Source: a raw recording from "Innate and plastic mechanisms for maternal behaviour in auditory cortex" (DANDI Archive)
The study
Mouse pups away from the nest emit ultrasonic distress calls, and virgin females can learn to retrieve them while co-housed with a mother and litter. The authors imaged calcium in excitatory or inhibitory neurons of the auditory cortex of female mice while playing tones, recorded pup calls and tempo-morphed calls, to ask how much of the cortex's sensitivity to calls is innate and how experience and oxytocin shape it.

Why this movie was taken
It is one of many recordings made to compare cortical responses across females with different pup experience. It shows the left auditory cortex, in vivo, of a pup-experienced (co-housed) virgin C57BL/6 female. A calcium indicator (type not stated) labels excitatory neurons; a cell brightens as calcium rises with firing. Prototypical calls (the most common interval between syllables) and non-prototypical calls were played; the session name suggests j8a (prototypical), j1a and j3a (non-prototypical), but sound times are not stored. One grey two-photon panel, 0.256 s per frame, 59.14 s, from raw frames 26-259 of 1220. Running mean of 3 frames (0.8 s), slight smoothing, fixed contrast, gamma 0.7; no motion or bleaching correction. Scale not recorded; the picture may be rotated or mirrored. The clip was not chosen for its content and may be uneventful.

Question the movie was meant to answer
Do excitatory neurons in the auditory cortex of an experienced virgin change their calcium signal while pup calls are played, and if so, which cells and when?

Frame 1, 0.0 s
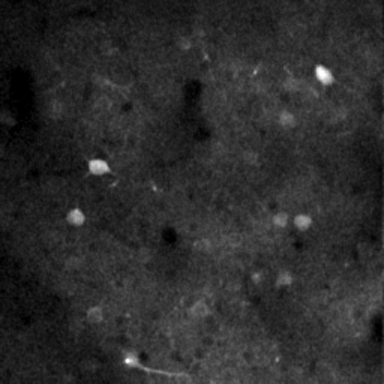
Excitatory neurons of the left auditory cortex lie here in a living female that has never given birth but has lived with a mother and litter. Sound reaches such cells mainly through the auditory thalamus and neighbouring cortical neurons, while local inhibition limits when they fire. Each spike opens voltage-gated calcium channels; the indicator binds the incoming calcium and brightens, then fades over hundreds of milliseconds or longer as pumps clear it. The experiment asks whether co-housing leaves these cells responsive to pup calls, including calls whose syllable intervals depart from the common one, as other work on maternal cortex would suggest.

At this moment the population looks sparse at rest: about ten cell bodies stand out from a dim neuropil of fine axons and dendrites, which is crossed by dark gaps, probably blood vessels. A few somata are very bright and evenly filled, apparently including the nucleus, which often marks heavy indicator expression rather than strong firing. Fainter, ring-like cells, such as those in the lower part of the field, probably keep indicator out of the nucleus and may have more room to brighten. One neuron near the lower edge extends a long, bright process. A single frame cannot separate activity from expression, so this is only the baseline.

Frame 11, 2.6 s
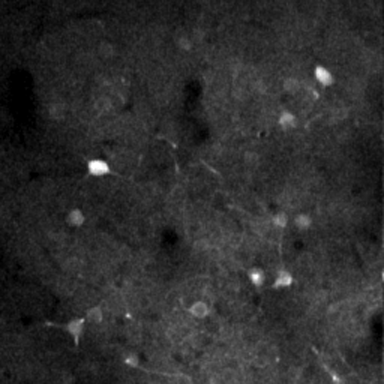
Firing passes through different excitatory neurons in turn rather than recruiting the population at once. Thin processes near the central vessel brighten by 0.5 s, fade, and return by 2.6 s. A beaded process at lower left follows at 1.3 s. By 1.8 s a previously invisible neuron beside it shows its soma and several dendrites, while the bright left-hand neuron brightens along with its dendrites. Calcium rising in soma and dendrites together suits a burst of spikes propagating back into the dendrites and opening calcium channels there.

By 2.6 s the lower-left neuron is already fading, but two adjacent neurons at lower right have brightened sharply, probably through shared input or coincidence. Most other somata and the vessels stay put, so a focus shift is unlikely to explain this. The left-hand neuron's even filling therefore did not mean it was unresponsive. Without sound times, call-evoked and spontaneous firing cannot be separated.

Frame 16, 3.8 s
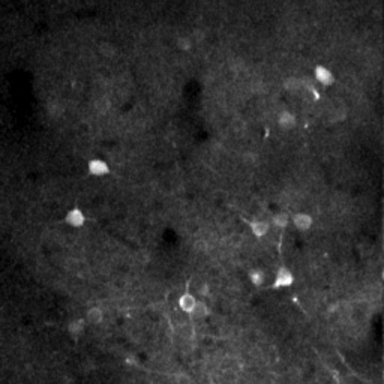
Several excitatory neurons probably fire almost together here, the first joint recruitment of the clip. From 3.3 s, three neurons strengthen within about half a second: one at left with short dendrites, one with a single dendrite joining the two dim somata above the lower-right pair, and a ring-shaped cell beside the earlier ring cell, now with processes above and below. The triangular neuron of the lower-right pair fills out with its ascending process over the same moments. Shared input, perhaps sound-driven, could explain the timing. Soma and dendrites filling together suits spikes that propagate back into the dendrites, and the ring cell's dark nucleus fits indicator kept in the cytoplasm or calcium that has not yet reached the nucleus.

The tissue barely moves meanwhile: the central vessel keeps its width and the left middle soma its brightness, so a change of depth is a poor explanation. The processes near the central vessel and the rim of the older ring cell, both brighter at 2.6 s, fade as expected while pumps clear calcium. Within the lower-right pair, the other soma dims as the triangular one brightens, so the two no longer change together.

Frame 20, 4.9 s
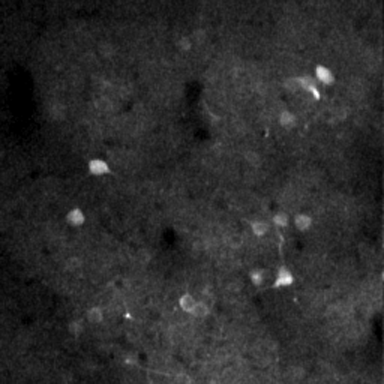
The neurons that rose together now clear their calcium while firing moves to other cells. The left-hand neuron, the single-dendrite neuron above the lower-right pair and the ring-shaped cell dim progressively from about 4 to 4.9 s, and their processes thin or disappear before their somata. That smooth fall over a second or two fits pumps removing calcium after a burst, with thin dendrites, which have much membrane for their volume, clearing it first. The tissue around them holds still and the central vessel is nearly unchanged, so sliding back through the imaging plane is not needed to explain the fading.

The triangular neuron of the lower-right pair peaks near 4.1 s and stays bright along with its ascending process, so it may be firing on or clearing calcium slowly. The beaded process at lower left, last bright at 1.3 s, brightens again from 4.1 s. A process beside the upper-right bright soma, already raised by 3.3 s, brightens a second time from 4.6 s. Both look like new activity, and a short process also appears beside the central vessel at 4.9 s, in a different place from the earlier ones.

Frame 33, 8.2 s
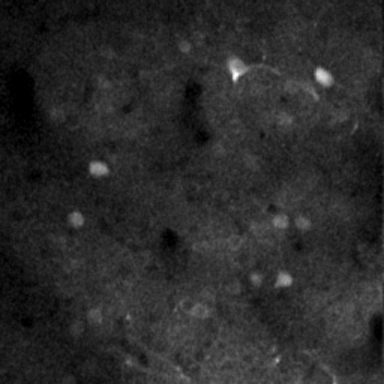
A previously silent excitatory neuron near the top of the field probably fires a burst, while cells active earlier clear their calcium. It is indistinguishable from neuropil at 7.2 s, shows a soma at 7.7 s, and by 8.2 s is brighter, with a tapering base and a curved dendrite. Soma and dendrite filling together suggests spikes opening calcium channels throughout the cell. The nearby bright soma and the central vessel's outline change little, which favours firing over axial movement, although the field has shifted slightly sideways.

Before this, the bright left-hand neuron interrupts its long decline and brightens again to a peak near 6.5 s, and the soma below it follows with a smaller rise at about 6.9 s. A spot near the lower edge peaks around 6.7 s. The triangular lower-right neuron instead dims steadily over about three seconds, losing its ascending process by 6.7 s, and the process beside the upper-right soma fades similarly. This slow, one-way decline fits calcium clearance after firing. Activity thus remains sparse and staggered; whether a call triggered it is unknown.

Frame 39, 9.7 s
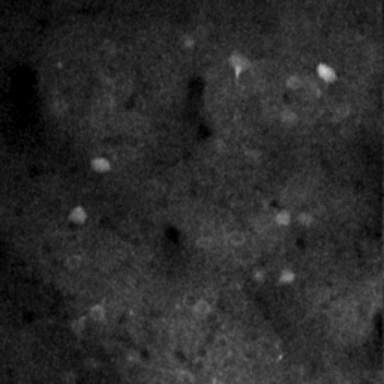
The tapered top neuron is probably clearing calcium after its burst, while the tissue slides slightly sideways. Its soma dims steadily from 8.2 s and its curved dendrite is almost gone by 8.7 s. A thin process drops out of view before a thick soma if the plane shifts, and its faint calcium signal is also lost first as pumps clear it, so this order alone does not decide between them. The soma's course does: the whole field drifts one way, back and then the other between 8.2 and 9.7 s, yet the neuron keeps fading smoothly through it, as clearance predicts and as a cell carried in and out of the plane would not.

Movement still affects fine detail. By 9.7 s the neuron's basal process looks longer and sharper even as the soma fades, long processes near the lower edge and beside the upper-right soma disappear, and ring-like somata emerge near the centre and lower left.

The lower of the two left-hand somata brightens modestly and turns angular from 9.2 s, which could be firing or a new slice. No synchronous population response to a call is evident.

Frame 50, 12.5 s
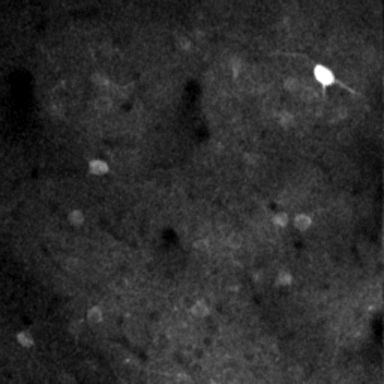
The upper-right excitatory neuron fires what is probably a strong burst, the clearest candidate for real activity so far. Its soma starts to rise by 10.2 s and reaches the display limit around 11.3 s, when three dendrites fill, one of them long and curving. Back-propagating spikes opening dendritic calcium channels would explain this. The faint somata beside it and the vessels barely change, so axial movement alone is unlikely. By 12.5 s its dendrites are fading, as expected if thin processes, with much membrane for their volume, clear calcium fastest; the clipped soma cannot show whether it is declining too. Its bright, even filling at rest therefore did not mean it was unresponsive.

A neuron near the lower-left corner appears by 10.2 s and persists, and the right-hand soma of the middle-right pair brightens with a ring-like rim only at 12.5 s. The lower left-hand soma and the top neuron keep fading. Firing remains staggered, and its link to calls is unknown.

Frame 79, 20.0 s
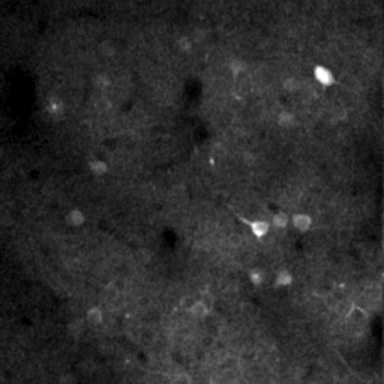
Several excitatory neurons that were active earlier probably fire again, in a different combination and order. By 15.1 s the ring-shaped cell with processes above and below returns, its nucleus still dark, and the triangular neuron brightens along with its ascending process. The neighbouring ring cell strengthens at 16.4 s as the first fades. The triangular neuron stays bright until about 17.7 s, then dims, its process disappearing by 18.7 s as calcium is probably cleared. The tapered top neuron that fired at 8.2 s rises again from 16.6 s to a smaller peak near 17.7 s, so it too is a repeatedly active cell.

At 20.0 s the single-dendrite neuron beside the middle-right pair is bright again, while the triangular neuron's partner rises. At 3.8 s the ring cell and single-dendrite neuron rose together; now they are about five seconds apart, so their earlier synchrony may have been chance or a response to one particular input.

The upper-right neuron loses most of its dendritic signal over about five seconds while its soma stays bright, consistent with clearance after its burst. Recurrence could reflect repeated calls or ongoing spontaneous firing; without sound times, neither is favoured.

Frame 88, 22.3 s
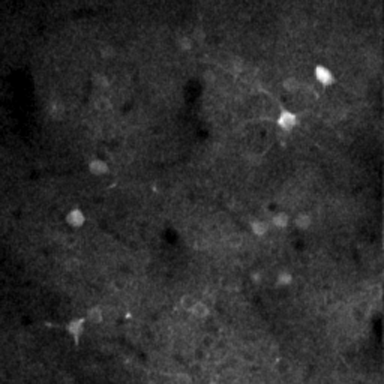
A partial repeat of the opening sequence appears in the lower-left neurons, a hint of recurring shared drive. The beaded process brightens by 20.5 s. The neighbouring lower-left neuron then emerges with its dendrites by 21.0 s as the lower left-hand soma rises, and both are strong at 21.5 s. By 22.0 s a faint soma below the upper-right neuron brightens sharply, and at 22.3 s several radiating dendrites fill, one very long. This is probably a burst with back-propagating spikes, since vessels and neighbouring somata barely change.

At 1.3-2.0 s, about 20 s earlier, the beaded process, the lower-left neuron and this same upper soma also rose one after another, the last only weakly. Then, however, the upper left-hand cell joined them rather than the lower one, which rose separately near 3.8 s. A repeated call could produce such an order, but so could a local circuit active on its own, and two episodes cannot rule out chance. The lower-right pair does not follow this time; its left member fades instead.

Meanwhile the single-dendrite neuron dims steadily over two seconds, losing its dendrite by 22.0 s, as expected for calcium clearance. The right-hand soma beside it also dims.

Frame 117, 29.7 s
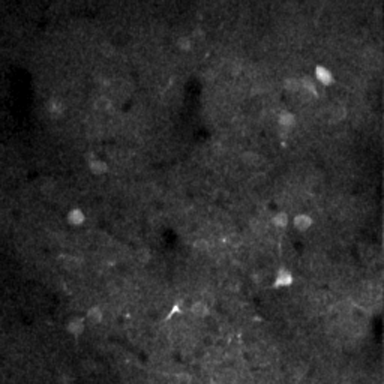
Two lower-left excitatory neurons probably fire together again, which supports some shared drive. The lower left-hand soma and the lower-left neuron both fade until 26.1 s. By 27.1 s both have recovered, the former with long dendrites and the latter with short processes; the dendrites are lost by 28.4 s while the somata fade more slowly. This comes about six seconds after their joint rise at 21.5 s. The lower-left neuron's only earlier clear burst, near 2 s, lacked the left-hand soma, so neither a fixed rhythm nor a fixed pairing is evident. Repeated calls or spontaneous local activity could both produce it.

The neuron below the upper-right soma loses its dendrites by 24.8 s, then dims over about five seconds, fitting calcium clearance. Others fire separately: the single-dendrite neuron around 24.3 s, then a cell beside the upper-right soma, whose thick process peaks near 26.4 s.

From 28.9 s another small group rises together: the triangular neuron with its ascending process, the right-hand middle soma, and a sharp forked process beside the ring cells. The older ring cell beside that process keeps its brightness, so activity in the process is more likely than a new slice through the tissue.

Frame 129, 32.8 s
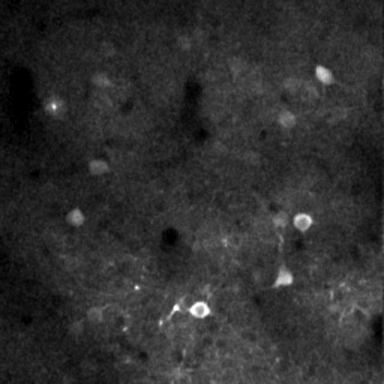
Several excitatory neurons in the lower right of the field probably fire almost together, the strongest joint recruitment so far. Between 32.3 and 32.8 s the ring-shaped neuron beside the forked process and the right-hand middle soma brighten sharply, while the triangular neuron and its ascending process, the forked process and fine processes farther right also rise. Both strongly responding somata gain a bright cytoplasmic rim around a dimmer nucleus, as expected when calcium enters from the cell surface. Shared sound-driven input or a local spontaneous event could explain this. The upper-right soma stays steady and the field is nearly still, which argues against movement.

Before this, the triangular neuron and forked process dim over about two seconds, fitting clearance. Separately, an upper-left neuron fills its dendrites by 31.7 s, then loses them, and a compact spot nearby peaks around 32.3 s. The lower left-hand soma brightens again at about 31.0 s while the lower-left neuron keeps fading, so those two cells are not always coupled. At 31.7 s a curved process lights up beside the ring-like neighbour of the lower-left neuron; no soma rises clearly with it.

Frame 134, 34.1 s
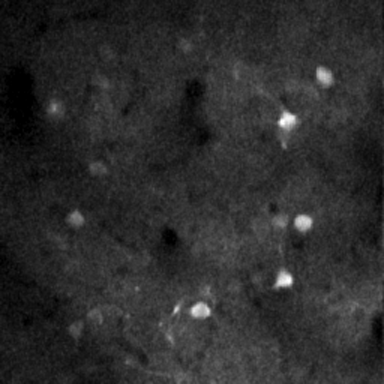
The neuron below the upper-right soma probably bursts again, about 11 s after its last burst, just behind the lower-right group. Its soma rises from 33.0 s, and by 33.3-33.5 s two dendrites fill, one running far toward the top of the field, as back-propagating spikes would cause. Both dendrites fade by 34.1 s while the soma stays bright. The short lag may reflect a shared event spreading through the circuit, but 0.8 s averaging blurs the order.

The two ring-like somata lose their bright rims and become evenly filled by 33.8-34.1 s. Calcium probably enters the nucleus late and leaves it slowly, so the nucleus catches up as cytoplasmic calcium falls. If so, these nuclei contain indicator, and I was wrong to infer its exclusion from a dark centre. The right-hand middle soma also loses its tapered base, so a slight plane shift may contribute. The forked process brightens along its lower branches, then fades; the triangular soma stays bright as its ascending process dims.

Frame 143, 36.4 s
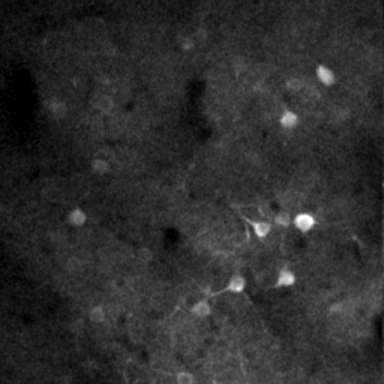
A different combination of lower-right excitatory neurons probably fires together, after the previous group has spent almost two seconds clearing calcium. Between 35.8 and 36.4 s, a neuron silent until now emerges with a long process. It lies between the triangular neuron's partner and the ring cells, and the partner itself stays dim. A neuron left of the middle-right pair, the earlier single-dendrite cell, fills its soma and several branches, the right-hand middle soma brightens sharply again, and the triangular neuron begins to recover. The field starts to slide sideways slightly, but the left middle soma and nearby vessel look much the same, and branches filling along with somata favour firing.

This comes about 3.5 s after the last joint rise, but the ring-shaped neuron, strong then, keeps fading. Shared input, sound-driven or spontaneous, may therefore recruit overlapping rather than fixed groups; different calls could do this, but so could trial-to-trial variability.

Beforehand, the neuron below the upper-right soma loses its dendrites by 34.8 s and its soma dims more slowly, while the forked process also fades, all consistent with clearance.

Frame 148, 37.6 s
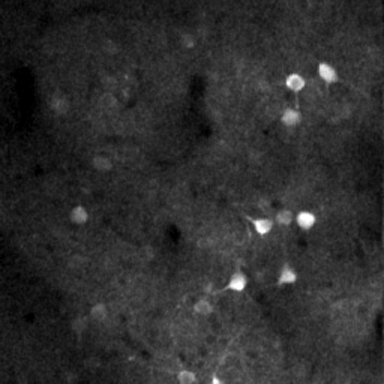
Recruitment probably passes from the lower-right group to excitatory neurons higher up, so the joint rise at 36.4 s leads into staggered firing. The newly active neuron left of the pair keeps brightening to about 36.9 s, and the triangular neuron joins it, its ascending process filling by 36.6-36.9 s. That process and the single-dendrite neuron's branches then fade by 37.6 s while the somata stay bright, as expected if thin processes clear calcium first.

The upper-right neuron fires again: its soma rises from 36.9 s to a peak near 37.4 s and a descending process fills. A nearly silent neuron beside it begins to rise around 37.1 s. By 37.6 s that cell has a sharp cytoplasmic rim, a dimmer nucleus and a filled descending process, suggesting a fresh burst. The soma below does not rise, which argues against axial movement as the main cause, although the whole field is now displaced sideways. Two neurons also appear at the lower edge, a ring-like one by 36.6 s and a brighter one with a process from 37.1 s, partly helped into view by that drift. A call followed by delayed responses, or spontaneous activity, could explain this sequence.

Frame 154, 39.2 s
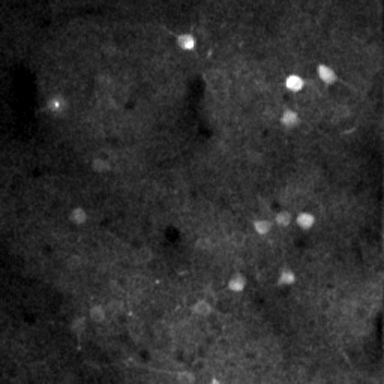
The neuron beside the upper-right soma completes its burst, and recruitment then passes to a neuron at the very top as the lower-right group clears its calcium. The bursting cell fills fine radiating dendrites by 37.9-38.1 s, and its dim nucleus catches up with the rim, which fits calcium reaching the nucleus late, although the display limit hides any remaining difference. Its descending process has almost gone by 39.2 s while the soma stays bright.

The top neuron, until now only a faint soma above the central vessel, rises from 38.4 s and gains a thin process by 39.2 s. It is not the tapered cell that fired at 8.2 s, which lies to the vessel's right and stays dark. The central vessel and the soma below the bursting cell barely change, so this is probably firing. A compact spot at upper left also brightens from 38.9 s, as it did near 32.3 s, perhaps a dendrite cut across.

The single-dendrite neuron, right-hand middle soma, triangular neuron and the newly active neuron to its left dim together, fine processes going first, as clearance predicts. Whether a call set off this handover is unknown.

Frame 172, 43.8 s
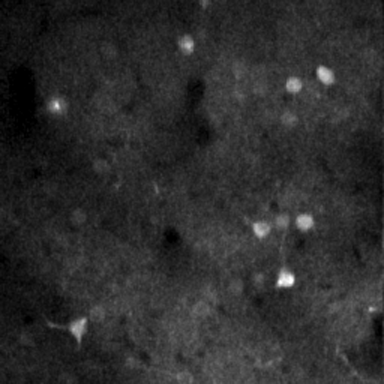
Excitatory neurons probably fire in two further joint episodes, about four seconds apart and with partly different members. By 39.9 s a branched process lights up just right of the ring cells and the triangular neuron brightens. This is not the earlier forked process, which lies on the ring cells' other side and stays dim; the soma nearest the branches keeps fading, so they may belong to a cell outside the plane. The triangular neuron's own partner reappears and peaks at 40.7 s as the right-hand middle soma and the lower-left neuron, with its dendrite, rise. The branches then fade over about two seconds, as clearance predicts.

At 43.8 s the triangular neuron flares with its ascending process, while the single-dendrite neuron recovers from near invisibility and the lower-left neuron fires again. The right-hand middle soma is not rising with them. The field shifts slightly, but the nearly steady left middle soma argues against movement as the main cause.

The triangular neuron has now risen near 29.7, 32.8, 36.6, 39.9 and 43.8 s. This roughly 3-4 s spacing suggests repeated sound more than earlier notes did, though a spontaneous cortical rhythm remains possible. Meanwhile the neuron left of the pair, the top neuron and the neuron beside the upper-right soma dim, probably clearing calcium.

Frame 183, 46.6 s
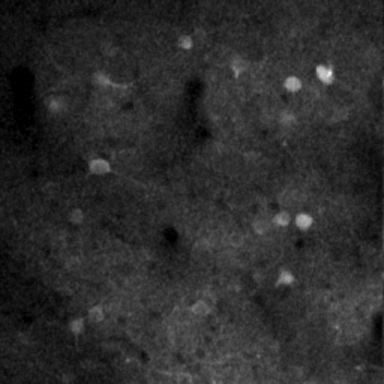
Recruitment probably moves from the lower half of the field to the upper half, as the 43.8 s group clears its calcium. The lower-left neuron peaks at 44.3 s, then loses its dendrite and dims over about two seconds; the triangular and single-dendrite neurons fade in parallel. The right-hand middle soma rises from 44.5 s to a peak near 45 s, so it joined late rather than not at all, and the neuron beside the upper-right soma brightens modestly just after it.

By 46.1 s the upper-left neuron appears with a curved process and the upper-right soma brightens slightly. By 46.6 s the upper left-hand neuron, quiet for many seconds, rises sharply with thin dendrites, and the tapered cell right of the central vessel emerges. That is the neuron that fired at 8.2 s and again near 17.7 s, so its repeated bursts are now well supported. Slight drift may help expose these cells, but the steady lower vessel and the filled dendrites favour firing.

A new sound or spontaneous activity could recruit this different group; the triangular neuron has not yet risen again to test its 3-4 s spacing.

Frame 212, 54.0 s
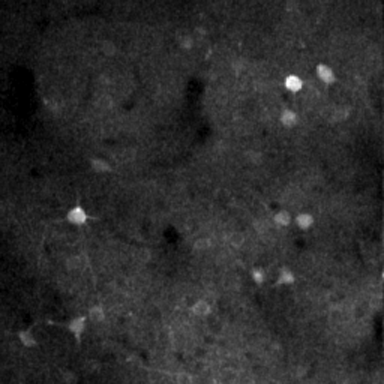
Excitatory neurons continue to fire in overlapping, staggered groups, with recruitment passing from lower-left to right and back to left. By 48.9 s the right-hand middle soma brightens, and by 49.7 s the lower-left neuron, with its process, and the triangular neuron have risen. At 50.7 s the neuron below the upper-right soma bursts with radiating dendrites. By 51.5 s the right-hand middle soma recovers and the triangular neuron's partner rises, reaching a strong peak at 52.0 s. At 52.7 s the neuron beside the upper-right soma flares with a descending process, while the ring-shaped neuron regains a cytoplasmic rim. By 54.0 s the lower left-hand neuron, dim until 52.7 s, bursts with radiating dendrites, and the lower-left corner neuron reappears. The filled dendrites favour firing over movement, although the field shifts slightly. The 46.6 s group fades, consistent with clearance.

The triangular neuron rises at 49.7 s, about six seconds after 43.8 s, and again more weakly at 53.0 s. Its 3-4 s spacing therefore returns after a gap, as if it skipped or barely responded to one event, while the right-hand middle soma has kept a similar spacing since 45 s. Sound-driven and spontaneous firing remain indistinguishable.

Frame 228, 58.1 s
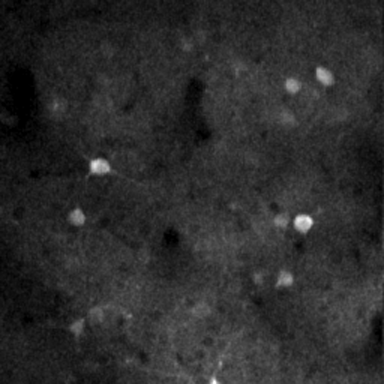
Excitatory neurons probably keep firing in staggered bursts, and the two left-hand cells do so in turn. The lower left-hand neuron keeps its short dendrites until about 55.3 s, loses them by 56.1 s, then dims over two seconds, as clearance predicts. The upper one, faint at 56.1 s, shows a rimmed soma and dendrites by 56.8 s, then a more even fill by 58.1 s, consistent with a fresh burst whose calcium reaches the nucleus late. Vessels stay steady.

The right-hand middle soma flares at 54.8-55.3 s, falls, and flares again at 58.1 s. Its rises since 45 s are roughly 3-4 s apart, compatible with repeated sound or spontaneous bursting. The triangular neuron rises modestly to 57.1 s, while the lower-left neuron fades.

The beaded process near the lower-left neuron, bright before at 1.3, 4.6 and 21.0 s, lights up again at 55.3-55.8 s with fine branches, then shrinks to a spot by 56.8 s. At 1.3 and 21.0 s the lower-left neuron followed it; this time it does not, so the process probably belongs to another, out-of-plane cell. A lower-edge neuron and its process brighten from 57.6 s. Over the clip, individual cells clearly change, but without sound times none can be called call-responsive.

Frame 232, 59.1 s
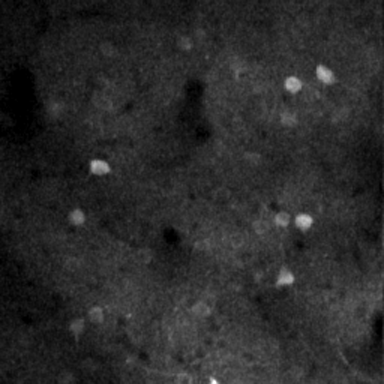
Some neurons clear their calcium as the clip ends while others probably begin to fire again, although slight tissue movement makes these last rises less secure than the fading. The upper left-hand neuron loses its dendrites by 58.9 s while its soma dims more slowly, and the right-hand middle soma dims steadily; both fit clearance after their bursts. The lower-edge neuron's process fades while its soma stays bright, which clearance from thin processes also explains. Meanwhile the triangular neuron strengthens from about 58.9 s and regains its ascending process by 59.1 s, and the left-hand cell of the two bright upper-right somata rises gradually, with a brighter rim.

The field slips sideways at about 58.4 s and back again by 59.1 s, and faint ring-like somata emerge near the middle-right pair and toward the centre, so a small change of plane is possible. But the surrounding neuropil stays much the same and the central vessel broadens only slightly, so new firing is at least as likely. The clip shows sparse, staggered activity overall, but call responses still cannot be assigned without sound times.

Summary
Excitatory neurons of auditory cortex combine thalamic and local cortical input, while inhibition keeps firing brief and sparse. Spikes open calcium channels, the indicator brightens, and pumps then clear the calcium, usually from thin dendrites before somata. Here a dim resting population fires in staggered bursts throughout. A few lower-left cells and a lower-right pair brighten by 2.6 s, a joint rise follows at 3.3-4.1 s, and the upper-right neuron bursts at about 11 s. Two left-side cells, the lower left-hand soma and the lower-left neuron, fire together near 21.5 and 27 s, but not at 31 s. The two clearest joint events follow: at 32.8 s the ring-shaped, right-hand middle and triangular neurons rise together with many fine processes, and at 36.4-36.9 s a partly different group does, including a neuron silent until then. Activity passes to upper cells by 39.2 s, and overlapping groups continue to about 58 s. The tissue slips sideways near 8-10 s, stays displaced from about 36.6 to 44 s, and slips again several times later, but most cells rise and decay smoothly through this, as calcium signals should. A tapered cell right of the central vessel fires at 8.2, 17.7 and 47.1 s; the top neuron of 39.2 s is a different cell.

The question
The movie answers this partly. Many excitatory neurons do change their calcium signal, but without sound times none can be called call-responsive, nor can responses to prototypical and non-prototypical calls be compared. The firmest changes are the upper-right neuron with its dendrites (11-12.5 s), the neuron below it (22.3, 33.5 and 50.9 s), the ring-shaped and right-hand middle neurons (32.8 s), the previously silent neuron left of the lower-right pair (36.4-36.9 s), the neuron beside the upper-right soma (37.6-39.2 and 53 s), and the triangular neuron's partner (52.0 s). The best candidates for sound-driven cells are the right-hand middle soma, whose nine rises from 29.4 to 58.1 s come on average 3.6 s apart, and the triangular neuron, which rises every 3-4 s from 29.4 to 43.8 s and again after a 5.9 s gap. Two other clips of the same mouse hearing prototypical or tempo-morphed calls show no common spacing of this kind, so a sound schedule remains a guess. One animal without a naive comparison cannot show an effect of experience.

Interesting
1. Several somata brighten first as a rim, then fill evenly (32.8-34.1 s, 37.6-39.2 s). Calcium probably reaches the nucleus late, where in other neurons it influences transcription. In cultured hippocampal neurons the nuclear envelope itself causes no measurable delay (PMC1950097), so the lag may simply be the distance calcium must diffuse from the cell surface, or slow removal from the nucleus. Confidence is moderate, because plane shifts and the display limit interfere. Faster imaging with a nuclear-targeted indicator would test it.

2. Joint events recruit overlapping rather than fixed groups: the ring-shaped neuron joins at 32.8 s but keeps fading at 36.4 s. Only the 36.4 s event gathers more cells than independent firing would usually produce; the 32.8 s one could still be coincidence. Different calls might recruit different groups, or responses might vary between trials. The changing membership is fairly secure, its cause unknown. Many repeats of each call, silent trials and recorded sound times would separate these.

3. The whole field is displaced, by less than a fifth of a soma's width, at 9.7 s and from about 36.6 to 44 s, so the brain may shift with body movement. The 36.4 s event begins as the tissue starts to slide, whereas the 32.8 s one comes while it is still, and overall firing does not track the speed of movement. Most studies find less spiking in auditory cortex during movement (PMC6751373), so movement is not an obvious driver of these bursts, but state could still shape them. The displacement is clear, the behavioural link a guess. Simultaneous video, pupil tracking and a calcium-independent label would test it.

